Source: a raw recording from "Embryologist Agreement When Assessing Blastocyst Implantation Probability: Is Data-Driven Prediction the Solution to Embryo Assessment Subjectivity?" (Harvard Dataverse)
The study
Videos of human IVF embryos were graded for implantation probability by embryologists and by a model, and three embryologists also gave morphology scores. There are no treatment or control groups.

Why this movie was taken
It is one recording of the collection, made to supply embryo videos for grading; it was not chosen for a particular event, and its grade and outcome are not given. It shows one living human embryo in a round culture microwell of a time-lapse incubator (EmbryoScope-type, inferred). Grey is label-free transmitted light at one focal plane; there is no fluorescent marker. The large ring is the wall of the well. There are 464 frames, about 15 min apart (slightly uneven), from 0.5 h to 116.3 h on the instrument's clock; frame 100 = 25.3 h, 200 = 50.3 h, 300 = 75.3 h, 400 = 100.3 h. Clock zero is not stated (inferred: insemination). Pixel size, insemination method and culture conditions are unknown; no stimulus or treatment is recorded. The movie comes from a compressed file, shrunk to 360 px, with corner labels blanked, fixed contrast and no registration. Abrupt whole-field changes of position, focus or brightness are probably from the instrument or dish handling.

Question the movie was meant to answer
How does this embryo's appearance change during culture, and when, as a basis for judging its implantation probability?

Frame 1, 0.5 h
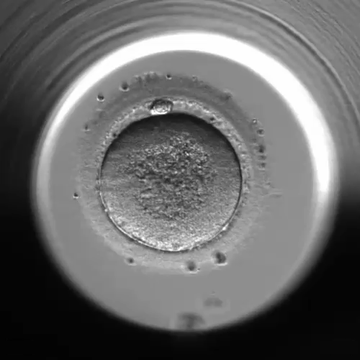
The subject is a human egg at the very start of development, a single cell carrying the cytoplasm, mitochondria, maternal RNAs and proteins that will run the first days. Around it lie a fluid-filled perivitelline space and the zona pellucida, the glycoprotein shell that will hold the blastomeres together. In a normally fertilized human egg, sperm-triggered calcium oscillations release the metaphase II arrest, a second polar body is extruded, and two pronuclei form and later break down before the first mitosis. Cleavage divides the cytoplasm without growth; the embryonic genome takes over mainly around the 4- to 8-cell stage, followed by compaction and blastocyst formation. This recording follows whether and when this embryo passes those steps, the raw material for judging its implantation potential.

At 0.5 h the cell is undivided and round, with one polar body-like cell in the perivitelline space, probably the first polar body, and no visible pronuclei. That fits an egg that has not yet finished, or has only just resumed, meiosis II, though one focal plane could hide a second polar body. Organelles make the central cytoplasm coarsely granular within a smoother cortex. The zona carries only scattered remnants, so the cumulus has been stripped, which suggests ICSI but does not prove it.

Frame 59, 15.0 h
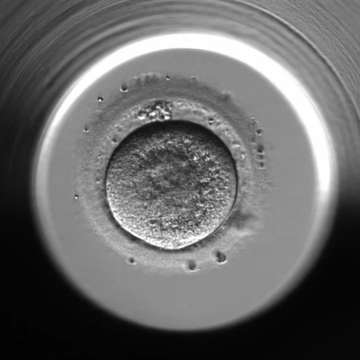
The egg has very probably resumed and completed meiosis II and entered the zygote stage. Between 2.3 and 3.0 h a second lobe appears beside the original polar body, and by 5.3 h a smooth-edged body lies against the egg next to the granular one, as expected for second polar body extrusion; the cluster then looks increasingly fragmented. This supports the earlier reading of an egg just being activated. The egg also shrinks by 3.0 h, losing about 6-7% of its diameter, while the zona barely changes, so the perivitelline space widens. Other human eggs also shrink between fertilization and pronuclear appearance (PMC10310608); fluid loss and cytoskeletal contraction probably contribute.

The organelles then reorganize: the compact granular core shifts off-centre by 5.3 h, and a faint rounded area with small dots appears in the clearer cytoplasm by 7.8 h, probably a pronucleus with nucleolar precursors. By 11.8-13.8 h a second, brighter rounded area lies next to it, so two pronuclei are likely, although neither outline is complete. By 12.5-15.0 h smoother cytoplasm occupies the centre, ringed by granules, which fits microtubules gathering the pronuclei centrally. The cell has not cleaved.

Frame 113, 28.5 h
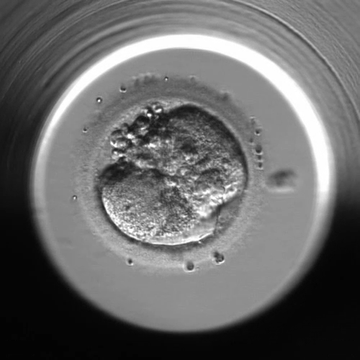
The zygote leaves interphase and is cut in two by a fast first furrow, shedding many fragments as it does so. From 17.3 to 25.0 h it stays round while small refractile dots, at first in two clusters, gather in the central cytoplasm. They are probably nucleolar precursor bodies lined up where two pronuclei meet, which strengthens the earlier pronuclear reading, though complete outlines are still missing.

The dots fade at 25.3 h and are gone by 25.5 h, so the pronuclear envelopes have probably broken down, near the late end of the range for euploid human embryos (PMC11540439). The cell then develops flattened sides and a broad dent by 26.3 h, as the mitotic cortex contracts under actomyosin tension, and is rounder again by 27.5 h.

At 27.8 h a furrow cuts in from two opposite sides, and by 28.0 h a boundary crosses the whole cell between two large masses. A cluster of small fragments appears at the polar body end of the furrow in the same 15 min, so they probably pinch off from cortex blebbing around the contractile ring. By 28.5 h the boundary is blurred, the contents are uneven and a clear lobe bulges opposite the fragments. An unstable cortex, a partly regressing furrow or overlapping cells could explain this. Such fragmentation removes cytoplasm and usually lowers morphology scores.

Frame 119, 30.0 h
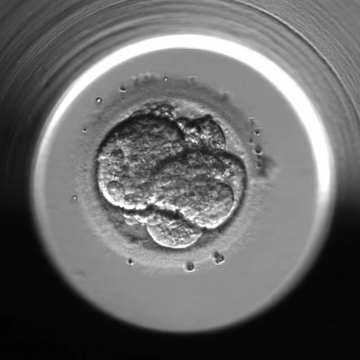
The embryo goes through a turbulent end to its first cytokinesis, and the boundary that crossed it at 28.0 h does not stay clear. At 28.8 h a cleft still separates the lower cell on the side opposite the fragments, and an organelle-free lobe balloons there, probably a bleb where membrane has detached from weakened actomyosin cortex. By 29.0 h the border is lost over much of its length, so the furrow may have partly regressed, or the cells may now overlap.

From 29.0 h the whole embryo turns inside the zona, carrying fragments and lobe with it while remnants on the zona stay put. Contractile forces at the cortex probably drive this. Rolling of blastomeres with fragment shedding after the first division is known in other human embryos, and longer movement goes with fewer blastocysts (PMC6521525). A lobe beside the fragments at 29.3 h loses its boundary with the neighbouring large cell by 29.8 h, which suggests cytoplasm flowing back, although overlap could mimic this.

The clear lobe shrinks, then a larger granular body occupies its place by 30.0 h. Organelles may have streamed in through an open connection, or another cell has come into view. Two large blastomeres now dominate, with two smaller granular bodies. Without visible nuclei, fragments cannot be told from the products of an uneven multi-cell division.

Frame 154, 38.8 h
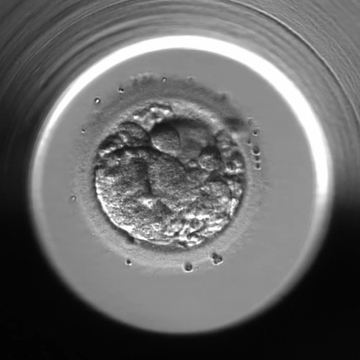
The embryo is coming out of its unstable first cytokinesis as a few large blastomeres among widespread fragments, and may be entering its second round of cleavage. At 30.3-30.5 h a third large granular body stands beside the two blastomeres, but its border with one of them breaks up from 30.8 h and is lost by 31.3 h. A furrow may have regressed or cytoplasm flowed back, although overlap could mimic this. By 31.5 h two large cells press together, and the lower granular body has shrunk to a small nub. That favours a bleb or fragment over a stable daughter cell, though it may have been resorbed or moved out of focus.

From 33.0 h small anucleate-looking bodies line much of the embryo's edge, and by 34.5 h they fill much of the perivitelline space. Blebs probably pinched off from a poorly anchored cortex, while cell rearrangement spread existing fragments.

By 35.8 h three large territories can be made out, including a smoother, paler one opposite the lower mass. It may be an organelle-poor cell or one out of focus. From 38.0 h a dark groove crosses the lower mass, either a new furrow or a border between overlapping cells. Three cells would be plausible at this age, but without visible nuclei the count is uncertain. Cytoplasm lost to this heavy fragmentation would lower the morphology score.

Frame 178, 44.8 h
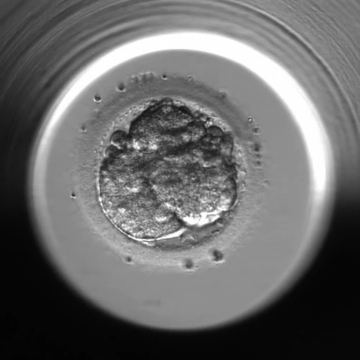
The embryo spends most of this interval between divisions, its blastomeres slowly rearranging among persistent fragments, and then turns over abruptly at the end. The groove seen at 38.8 h lengthens to reach the embryo's edge by 39.8-40.8 h, blurs, then returns by 43.8 h as a clean curved border around a bulging cell. That favours a real boundary between two blastomeres, either from a completed furrow or from neighbours sliding over each other, with cortical tension rounding one of them. Fragments stay packed along the edge until 44.0 h, with no clear sign of resorption.

Between 44.0 and 44.5 h the embryo reorganizes within two frames: the bulging cell broadens and shifts, a granular mass takes over the place of the pale territory, and part of the fragment-lined edge gives way to smooth cells beside a new fluid gap. The change is already large at 44.3 h, when the zona's remnants are still nearly sharp, so the cells have moved, probably driven by rising mitotic tension; a focus shift that follows only adds to it. By 44.8 h three large granular masses fill the zona. Fragments have probably been carried out of view, and the nature of the pale territory stays open. At least three blastomeres are likely; a fourth, common at this age in human embryos, could be hidden, and no nuclei are clear.

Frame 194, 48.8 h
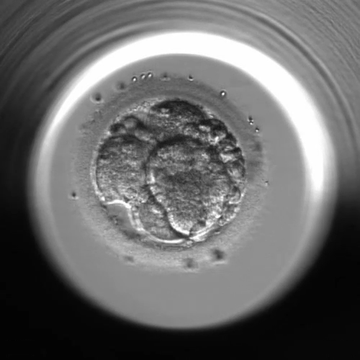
The embryo has probably entered another round of mitosis, with strong cortical contraction and uncertain cytokinesis. By 45.5 h two blastomeres round up with sharp borders, as expected when mitotic actomyosin tension rises, though a focus shift also sharpens them. The focal plane then changes little, so the later shape changes are more trustworthy. One of these cells becomes oval by 46.0 h and dented on one side from 46.3 h, consistent with a furrow beginning to close. By 47.3 h it stretches along a different axis, and by 48.8 h it is broad and pear-shaped without a complete furrow. The furrow may have regressed, or overlapping daughters may have turned.

Small bodies push out beside the dent from 46.3-46.5 h, suggesting renewed blebbing and fragmentation. Between 48.5 and 48.8 h, within a single 15 min step and without a focus change, the neighbouring large blastomere pulls away from the zona, opening a fluid-filled gap, and a smaller mass appears next to it. Unequal division or shedding of a large fragment could explain this. Four or more cells are possible, but with no nuclei visible the count remains uncertain.

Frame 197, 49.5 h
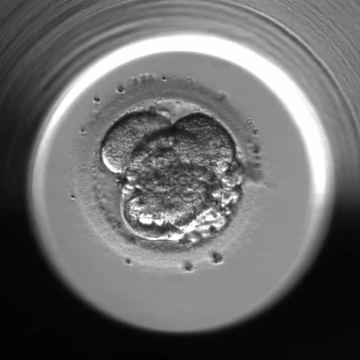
The embryo is in the most vigorous phase of this division round, with its blastomeres turning and reshaping inside the zona within about 45 min. The zona's remnants keep their places but regain much of their lost focus, so part of the new appearance comes from a different plane. Cells sliding off the zona and leaving open fluid cannot be explained that way, and are probably driven by mitotic cortical tension and shifting adhesions. By 49.0 h the pear-shaped cell and its smaller neighbour can no longer be followed, and the cluster has pulled away from part of the zona with a ragged, fragment-lined edge.

By 49.3 h two smooth, granular blastomeres meet at a deep cleft, and by 49.5 h both are rounder. They could be sisters from a just-completed furrow, or older cells rotated into view or into focus. Fragments now collect mainly on the opposite side, where a thin smooth membrane bulges beyond the granular cytoplasm by 49.5 h, probably a bleb on weakened cortex, or the edge of another cell. Overlap still hides the cell count, though at least three large masses remain.

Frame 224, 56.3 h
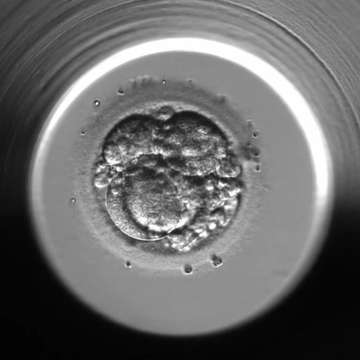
The embryo finishes its division round and settles into an interphase-like state, probably with at least four blastomeres. Most of the change comes early. By 50.5 h one of the two cells at the cleft is deeply dented, and by 51.8 h it has rounded out again, with fragments newly beside it. An aborted or completing furrow could explain this, as could a contracting cortex or a cell turning. The thin membrane bulge now holds evenly granular cytoplasm, so it was more likely the edge of a blastomere than the bleb I favoured at 49.5 h, although cytoplasm flowing into a bleb is not excluded.

From 53.0 h the same four large masses hold their places: the two at the cleft, the granular cell opposite, and a rounded one overlapping it. Relaxed mitotic tension and restored adhesion would explain this calm. The cells at the cleft look lumpier, probably from overlying fragments or reorganizing organelles. Fragments persist along one side, and without visible nuclei the count remains provisional. Four cells would be somewhat late by 56 h, but not exceptional.

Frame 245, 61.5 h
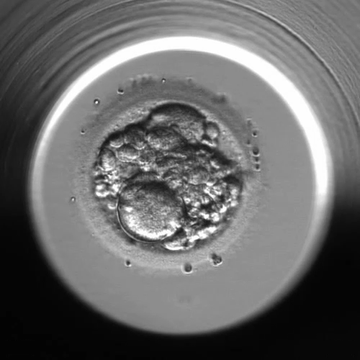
The embryo leaves its quiet phase and enters a third round of cleavage, accompanied by renewed fragmentation. Its four large masses change little until 58.0 h. By 59.0 h the overlapping blastomere rounds up with a sharper border, and by 59.8 h it stretches toward the two cells at the cleft, as expected when a spindle elongates in anaphase. At 60.5 h a rounded mass overlies one of those cells and a smooth round cell lies opposite. They may be sisters, although the second could be the formerly overlapped blastomere, now uncovered.

By 61.5 h the other cell at the cleft has given way to a cluster of small rounded bodies, its neighbour has become a flattened cap against the zona, and the centre is crowded with debris-like pieces. Cortical blebbing during a failed or uneven division could fragment a blastomere this quickly; fragments rotating into view are an alternative. Remnants on the zona hold position, so the embryo itself has rearranged. At least one intact, evenly granular blastomere remains, but the total cannot be counted.

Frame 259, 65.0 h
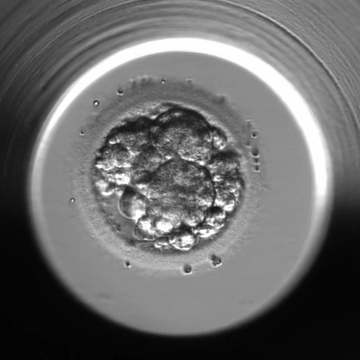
The embryo continues its third cleavage round, in which one blastomere probably divides and another may fail to finish, before the cells settle. The cell I called a flattened cap at 61.5 h stands up as a full blastomere crossed by a fold at 62.0 h, then shows as two overlapping smooth, granular masses by 62.8 h. That fits a furrow separating sisters, although a neighbour sliding over it could look similar.

The large round blastomere opposite loses its smooth outline at 62.0 h. By 62.8 h it has drawn back from the zona, and a smooth round body, probably a bleb or fragment, sits at its edge. A boundary crosses it at 63.3 h, but by 65.0 h one large, mottled mass lies near the centre. The furrow may have regressed, or sisters may now overlap.

After 63.8 h change slows, suggesting mitotic tension is relaxing. Fragments still crowd much of the periphery and distinct borders persist, so there is no clear compaction; the cell count remains uncertain.

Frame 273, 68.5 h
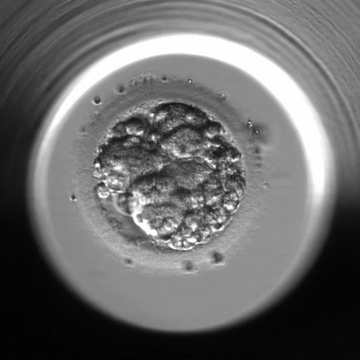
The embryo is mostly settled between divisions, with blastomeres shifting slowly against one another and possibly some early increase in adhesion. The lumpy region beside the central mass gives way to a broad granular blastomere by 66.8 h, which stays in view. A cell has probably spread or moved into focus from beneath the fragments, although fragments could also have rejoined it. The two overlapping masses suspected as sisters at 62.8 h now show a steadier border, which supports two separate cells.

The central mass keeps a sharp arc of cortex through 68.0 h, but a dark patch persists inside it from 66.3 h. That could be a cleft between stacked daughters, though overlying fragments are also possible. By 68.5 h its outline is broken by lumps; zona remnants change focus then too, so this may not be a new division. The smooth body at its edge is crowded by smaller ones at 66.3-67.3 h but stands out again as a translucent sphere at 67.5-67.8 h, so it was covered for a time, not resorbed.

Fragments still line much of the edge and cell borders remain distinct, so compaction is not established.

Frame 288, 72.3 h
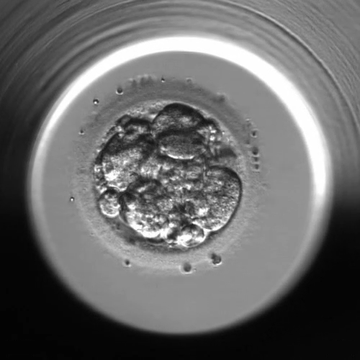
The embryo re-enters a burst of cortical contraction, and the central mass probably resolves into two blastomeres before the cells settle. Little changes until 69.0 h. At 69.3 h one rounded cell stands out from the central mass, and by 69.8 h two rounded, granular cells meet at a deep cleft there, while the fragments crowding the adjacent edge have given way to smooth cortex. Focus is nearly steady across this half hour, so the cells themselves have moved. A furrow could have closed, or the daughters suspected beneath the dark patch at 68.5 h could have slid apart.

The neighbouring central cell looks broad and round at 69.8 h, but by 71.5-72.3 h it is a narrow oval above lumpy material. It may have divided unevenly, or fragments may cover it; its narrowing starts by 71.3 h, before a refocus that sharpens it. Small bodies gather at the cleft from 70.0 h, probably displaced or newly shed.

At least five large cell-like bodies are now visible, perhaps fewer than the roughly eight cells typical of human embryos near 72 h, though others could be hidden. Borders remain sharp at 72.3 h, so compaction has not begun visibly.

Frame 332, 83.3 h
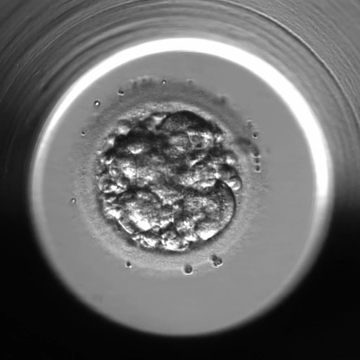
The embryo spends about seven hours in a quiet, interphase-like state, then enters another burst of cortical contraction and fragmentation. Through 79.5 h the large blastomeres keep their places and slowly reshape. The narrow oval cell broadens by 76.0 h, so partial covering or flattening now seems likelier than the uneven division I raised at 72.3 h. The single round body at the edge gives way to several smaller ones by 77.8 h, perhaps an anucleate fragment breaking up.

By 81.5 h the lateral blastomere beside these bodies rounds up and small bodies line the cortex nearby, while a granular cell appears centrally. Mitotic rounding would fit. By 83.3 h neither keeps a clear outline, and lumpy bodies occupy much of that half. Disordered cytokinesis with blebbing is probable, although embryo rotation could contribute; zona remnants barely shift.

The blastomeres opposite keep curved borders, so the blurred centre is not convincing compaction. The count remains uncertain.

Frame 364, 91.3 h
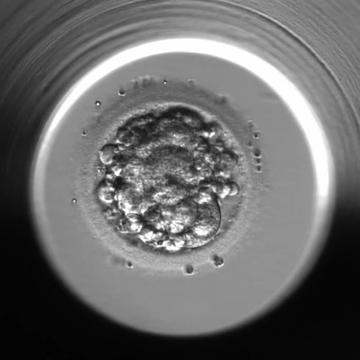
The embryo may be starting compaction late in its disordered cleavage, but two further bursts of contraction interrupt this interval. At 84.5 h individual blastomeres can still be made out: a broad granular cell lies beside a small rounded one, opposite the smooth-edged cell. Some cells have therefore come through the burst at 83.3 h intact, or moved back into view.

The rounded cell loses its border from 87.3 h, and at 88.0-88.8 h its region breaks abruptly into lumpy material. A second burst follows at 89.3-90.3 h, when a cell bulges up toward the zona and a deep cleft separates it from the rest by 89.8 h. Mitotic rounding with disordered or unseen division would fit both; zona remnants stay in focus, so the cells themselves move. The smooth-edged cell withdraws from the zona, slowly from 86.0 h and more clearly after 88.5 h, opening a fluid-filled gap.

By 91.3 h the bulging cell has sunk back and the middle is a more continuous granular mass, with rounded bodies outside along both flanks. In human embryos, E-cadherin adhesion and actomyosin tension at the outer cortex pull blastomeres together, and may do so here. Overlapping fragments could also hide borders, and the smooth-edged cell remains distinct, so compaction is at most partial. No cavity is visible.

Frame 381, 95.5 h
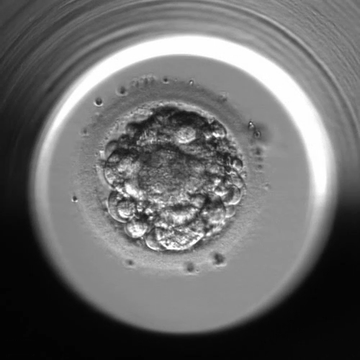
The embryo breaks into another round of contraction and probable division, so the compaction suggested at 91.3 h was at most partial, and in this part of the embryo does not hold. The smooth-edged cell narrows further until 92.8 h, then broadens by 93.5 h and the fluid gap beside it closes. Its withdrawal may therefore have been transient cortical contraction. By 94.0 h its territory holds several rounded bodies, and by 94.8 h a well-outlined granular cell lies between smaller neighbours. Cleavage is plausible, though blebbing, or cells rotating into view, could also explain it.

Nearby, thin clear membranes bulge beyond granular contents from 93.5 h, probably blebs on weakly anchored cortex. A clear lens-shaped body at 94.0 h does not persist, so it is not evidence of a blastocoel.

The broad granular centre persists but is bordered from the granular territory above it; it may be a large blastomere or a partly adherent core. The bright round body in that upper territory at 95.5 h coincides with a focus change, so it may not be new.

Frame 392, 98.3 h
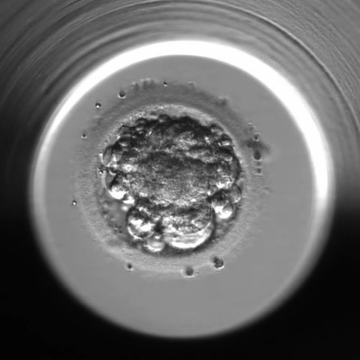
The embryo is probably compacting again, drawing its central cells into one mass while leaving fragments and at least one cell outside. Between 95.5 and 97.3 h the broad granular centre widens and its side borders fade. By 97.8 h it spans most of the embryo, with a smoother cortex along one flank that had been lined by small bodies. Rising cell adhesion and outer cortical tension would explain this, though one spreading blastomere or overlap could look similar. The border with the upper granular territory softens but remains, so compaction is incomplete.

The well-outlined cell opposite rounds up and stays separated by a deepening cleft. By 97.8 h its granules lie toward the core, leaving a clear crescent outside, perhaps organelle-poor cortex or a bleb. Fluid gaps open around it and its neighbouring rounded bodies, most clearly by 98.3 h, although a focus change then exaggerates edges. These bodies look excluded from the mass, which would reduce the cells available to build a blastocyst. No cavity is visible.

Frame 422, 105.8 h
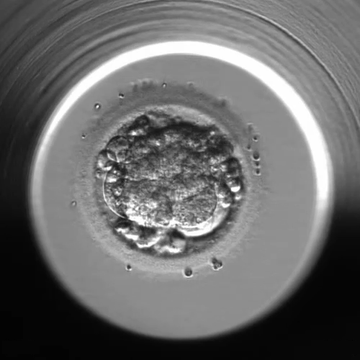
The embryo is compacting more convincingly, and it is drawing in the cell I described as left out at 98.3 h, so that exclusion was temporary. By 99.5-100.8 h that cell presses against the core and the cleft closes. It rounds up again at 102.0 h, then within one 15 min step it merges with the core's outline at 102.3 h, while granular cytoplasm spreads into the former fluid gap beside it. Its border returns at 103.5-104.3 h, but by 105.8 h it and its granular neighbour form a fairly smooth flank. Adhesion and outer cortical tension are probably winning over rounding, though borders remain visible and compaction is incomplete.

The recruited cell keeps its clear outer crescent for more than seven hours, too long for an ordinary bleb, so a stable organelle-poor cortex, perhaps from polarization, is likelier. A second thin membrane bulges on another flank from about 102.3 h. It could be a flattening outer cell, or a bleb or fluid pocket; it is not convincing evidence of a blastocoel. Fragments stay outside the mass. Compaction this unfinished at 105.8 h is late: euploid human embryos usually finish it by about 98 h (PMC11540439), and many are already cavitating.

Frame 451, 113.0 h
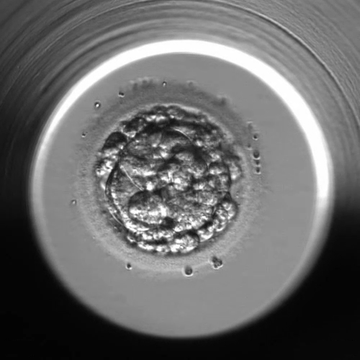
The embryo completes most of its late compaction and has probably begun to cavitate. Through 108.3 h its cells press closer, and by 109.5 h the recruited cell's clear crescent is lost into a smooth, nearly continuous outer contour, with fragments left outside. Adhesion and outer cortical tension probably drive this sealing. The thin membrane on the other flank persists and joins that contour, so a flattening outer cell, a possible trophectoderm precursor, now seems likelier than a bleb.

From 110.5 h curved clefts reappear inside the mass while its outer contour stays intact, unlike the earlier bursts that broke the edge. By 113.0 h thin, taut membranes border clearer spaces, and a rounded cell bulges among them. In human embryos, tight junctions seal the outer layer while sodium pumping draws water inward, so these may be early blastocoel pockets. Vacuoles or renewed cell rounding remain possible, since no single cavity is established. The mass has not clearly expanded; fragments crowd the perivitelline space and the zona is not visibly thinned.

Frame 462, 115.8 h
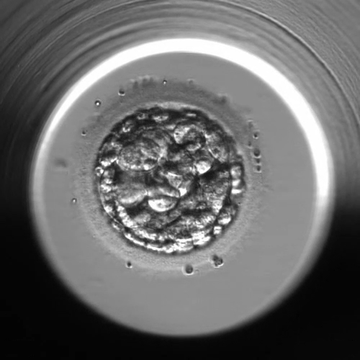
The embryo is probably cavitating, with fluid pockets opening and rearranging beneath a sealed outer layer. At 113.5-114.0 h clear spaces widen between the membranes on one flank. By 114.5 h they lie inside a curved, granular rim, as expected of flattened outer cells becoming trophectoderm. A smooth round body, either a vesicle or a fluid-filled pocket, stands out in this space at 114.8 h and is gone by 115.3 h, while smooth spaces persist between an oval granular cell and lens-shaped bodies. Pockets may be merging or collapsing, though cells moving through the focal plane could look similar. This favours early blastocoel formation over the renewed cell rounding I kept open at 113.0 h, but vacuoles remain possible.

Fluid uptake probably helps the mass fill out against the zona by 115.8 h, pressing fragments into a narrower rim. The zona has not clearly thinned, and neither a single large cavity nor a distinct inner cell mass is visible. At most, this is a late early-stage blastocyst.

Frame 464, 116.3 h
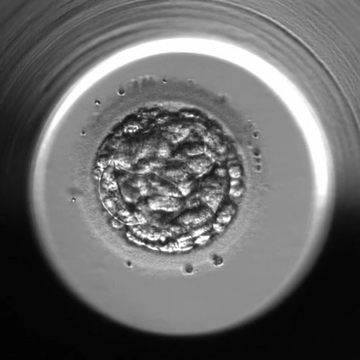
The embryo's outer layer is still reorganizing rapidly as the recording ends, probably while fluid accumulates beneath it. The oval granular cell loses its rounded border by 116.0 h, and by 116.3 h its territory is broad and lumpy, ending at a thin membrane that runs from the flank into the centre. The cell may have flattened or divided, or moved out of focus, but no sister pair is visible.

On the adjacent flank, a crescent becomes distinct by 116.0 h, with a taut outer membrane and a sharp inner border around granular contents. A stretched, trophectoderm-like cell is likeliest, though a fluid pocket holding fragments is possible. Some bodies there that I called fragments pressed against the zona may therefore lie beneath this membrane.

The clear spaces now look more crowded, and the embryo does not enlarge. Local collapse or cells crossing the focal plane could explain this. Cavitation remains probable but unproven at 116.3 h: no single cavity, distinct inner cell mass or zona thinning is visible.

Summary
A human embryo divides its egg cytoplasm without growing, using actomyosin to cleave its cells and later to help adhesion compact them. A sealed outer layer then pumps fluid inward to form the blastocyst.

This egg probably completed meiosis II by about 3-5 h, when a second body appeared beside the first polar body. Two faint rounded areas from about 12 h, and dots that vanished at 25.5 h, make two pronuclei likely, though their outlines were incomplete. The first furrow cut in from both sides at 27.8 h, with heavy blebbing and fragmentation from 28.0 h. Bursts of contraction and probable division followed around 44-50, 59-63, 69-72, 81-83 and 88-90 h, separated by quieter periods. At least four blastomeres were likely by 56 h, and about five cell-like bodies were visible by 72 h.

Possible partial compaction at 91 h gave way to renewed rounding at 93-95 h, then advanced from 97 to 110 h as a previously separate cell rejoined. Possible fluid pockets appeared from 113 h, but no single cavity was visible by 116.3 h.

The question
The movie answers the question partly. It shows when the embryo changes: undivided at 0.5 h, a few large blastomeres among fragments at 44.8 h, uneven cells with heavy fragmentation at 65.0 h, incompletely compacted at 95.5 h, and a smoother mass with internal membranes at 116.3 h. The first cleavage falls near the late end of the range for euploid embryos, but compaction and any cavitation fall beyond it (PMC11540439). Heavy early fragmentation, late compaction and unproven cavitation would usually lower the expected implantation probability, although progress after 97 h shows that development continued. The movie cannot give that probability: grade and outcome are absent, one focal plane hides cells and nuclei, and neither an inner cell mass nor a trophectoderm can be scored confidently.

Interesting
First, the embryo turned inside its zona at 29.0-30.0 h just after the first furrow, and a lobe, then a third large body at 30.5-31.3 h, lost its border with a neighbour. Rotation is fairly certain because zona remnants stayed put; cytoplasm return is uncertain. Membrane and cortical actin imaging in z-stacks of donated embryos could separate resorption from overlap.

Second, dents and boundaries formed and then disappeared around 28-31, 46-49 and 62-65 h. Some furrows may have regressed, leaving binucleate or aneuploid cells. My confidence is low. Live chromatin and membrane imaging, followed by single-cell sequencing of cells and fragments, would test this.

Third, one cell kept a clear outer crescent from about 97.8 to 105.8 h while rejoining the core, perhaps a polarized, organelle-poor cortex preceding trophectoderm fate. The persistence is fairly clear; polarity is a guess. Staining comparable embryos for apical aPKC or PARD6 and GATA3 would test it, with mitochondrial labelling to confirm organelle exclusion.

